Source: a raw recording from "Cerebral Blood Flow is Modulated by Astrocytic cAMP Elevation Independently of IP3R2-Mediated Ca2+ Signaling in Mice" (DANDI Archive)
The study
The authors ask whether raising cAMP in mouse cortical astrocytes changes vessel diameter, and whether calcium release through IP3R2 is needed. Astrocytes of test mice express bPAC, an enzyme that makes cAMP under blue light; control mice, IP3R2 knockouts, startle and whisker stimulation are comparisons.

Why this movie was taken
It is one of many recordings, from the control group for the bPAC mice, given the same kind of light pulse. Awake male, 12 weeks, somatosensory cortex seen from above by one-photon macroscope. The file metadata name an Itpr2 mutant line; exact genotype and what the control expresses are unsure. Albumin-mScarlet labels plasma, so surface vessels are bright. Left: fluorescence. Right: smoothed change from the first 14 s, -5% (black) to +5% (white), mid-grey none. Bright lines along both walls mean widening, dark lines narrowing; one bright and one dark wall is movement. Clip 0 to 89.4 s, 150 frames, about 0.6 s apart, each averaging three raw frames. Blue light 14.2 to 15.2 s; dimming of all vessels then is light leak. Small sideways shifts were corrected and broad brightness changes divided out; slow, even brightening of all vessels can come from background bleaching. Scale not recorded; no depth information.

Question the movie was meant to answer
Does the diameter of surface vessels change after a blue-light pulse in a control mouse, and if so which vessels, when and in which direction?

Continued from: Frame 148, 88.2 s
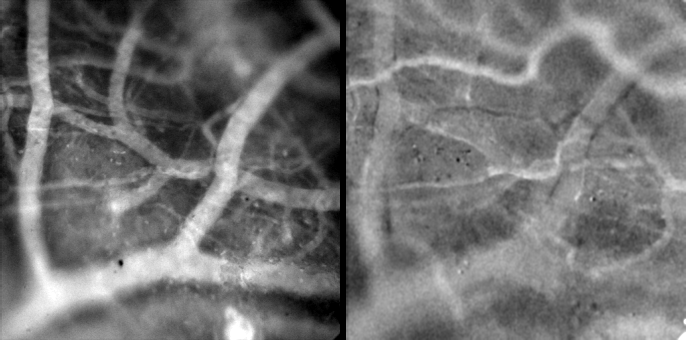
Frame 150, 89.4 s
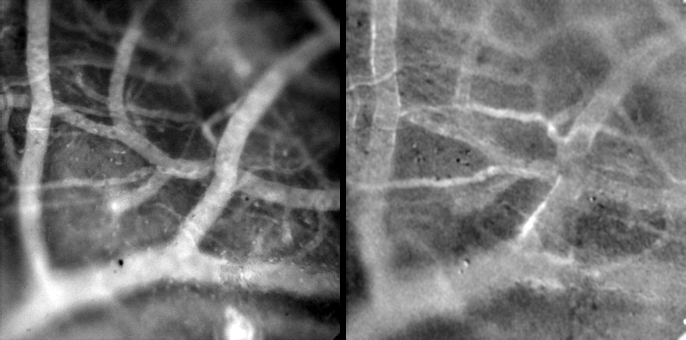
The arterioles take up their sequence again, without a lasting calibre change. The sinuous branch and its arch lose their strong plasma signal by 88.8 s, and both crossing branches fill along much of their length by 89.4 s, the upper one 5.4 s after its last strong pass at 84.0 s. Once more the sinuous branch dims as the upper crossing branch fills, so the two still trade plasma-rich blood in opposite phase.

The trunks are widening as the clip ends. At 89.4 s the upper edge trunk, with bright stretches on both walls, is about 4% wide and the lower central trunk about 3%, after 2% at 88.8 s; the central trunk's brighter lower wall also switches sides, so sideways movement is superimposed. Passive filling as the mouse moves is the likely cause, and its outcome is not seen. Across 74 s after the pulse, the larger vessels show only transient changes, of up to about 6%, in both directions and mostly like those before it, so this control gives no clear sustained response to light. The thin branches keep nearly the same width where it can be measured, but small arteriolar changes remain unresolved.

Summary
Pial vessels supply and drain the cortex: arteriolar muscle sets inflow, while veins mostly follow pressure passively. Here the wide trunks are probably veins. The thin crossing branches, which carry signal outward from the edge trunk's side and cross the veins without joining them, are probably arterioles.

Before light, the trunks already fluctuated by up to about 3% either way: narrow at 3.0 s, wide at 5.4 s, slightly narrow at 12.6 to 13.2 s. After the pulse at 14.2 to 15.2 s they kept doing so: a brief widening of 2 to 3% at 15.6 to 16.2 s, narrowing of 1 to 3% for much of 20 to 43 s, and the clearest shared widening, of 5 to 6%, from 43.8 s and mostly gone by 47.4 s. A single-frame shared widening of 2% came at 66.0 s, a local one of up to 5% in the lower central trunk from 77.4 to about 83 s, and another at 89.4 s. Passive filling and surface movement as the mouse moved probably explain these; image sharpness did not change at 43.8 s, so focus is a less likely cause.

The arterioles' plasma signal rose and fell throughout, in passes mostly 1.8 to 5 s apart. The signal fills the lumen rather than lining the walls and moves along each branch, so it is carried blood of varying haematocrit, not calibre change.

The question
The movie answers this partly. For the larger vessels, probably veins, I see no sustained widening or narrowing in the 74 s after the pulse. Their average width between 20 and 43 s was about 0 to 2% below the baseline mean, no narrower than in the first 4 s. The clearest widening began nearly 29 s after the pulse. The 15.6 s widening was closer in time but no larger than the one at 5.4 s. It cannot be dismissed: in another recording of the same subject a trunk widened by about 12% within about a second of the pulse and recovered in about 5 s, while a vessel measured in a control from another subject did not. A brief, startle-like reaction to light without the enzyme is therefore possible, and a bPAC recording also showed a fast, brief widening, of 9 to 10%.

For the arterioles, the sinuous and lower crossing branches kept their apparent width within about 2%, with no step after the pulse; smaller changes, and the narrowest branches, are not resolved. One mouse and one pulse cannot show that light has no effect.

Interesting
1. Plasma-rich packets travel along the thin branches. Signal in the far onward branch follows the middle of the upper crossing branch by about 0.6 s, before and after light alike, and the delay grows with distance, as in flow. The fluctuation is strongest at about 0.3 to 0.55 Hz, slower than breathing or heartbeat and mostly faster than vasomotion at 0.05 to 0.25 Hz (PMC12361817). I am fairly sure it is real and slow, and unsure of its cause. Labelled red cells, fast imaging, ECG and breathing records would test it.

2. The sinuous branch is plasma-poor just when the upper crossing branch is plasma-rich, with no delay, throughout the clip. A junction upstream may divide red cells unevenly between them, as happens in smaller cortical vessels (PMC6750893). The opposite phase is measured; the junction is a guess. Connectors link these branches (37.2 s) and carry changing signal (60.6 to 70.2 s), so blood may also change route. Line scans in each branch and imaging of the parent vessel would decide.

3. The two trunks widened together at 43.8 s, while the central trunk's segments moved in opposite directions at 34.8 and 62.4 s, and its lower segment alone widened from 77.4 s, mostly by one wall. Venous pressure and brain deformation may both follow body movement. I am confident about the displacements and the size of the changes, less about their cause. Body video and two-photon cross-sections would separate filling from tilt.

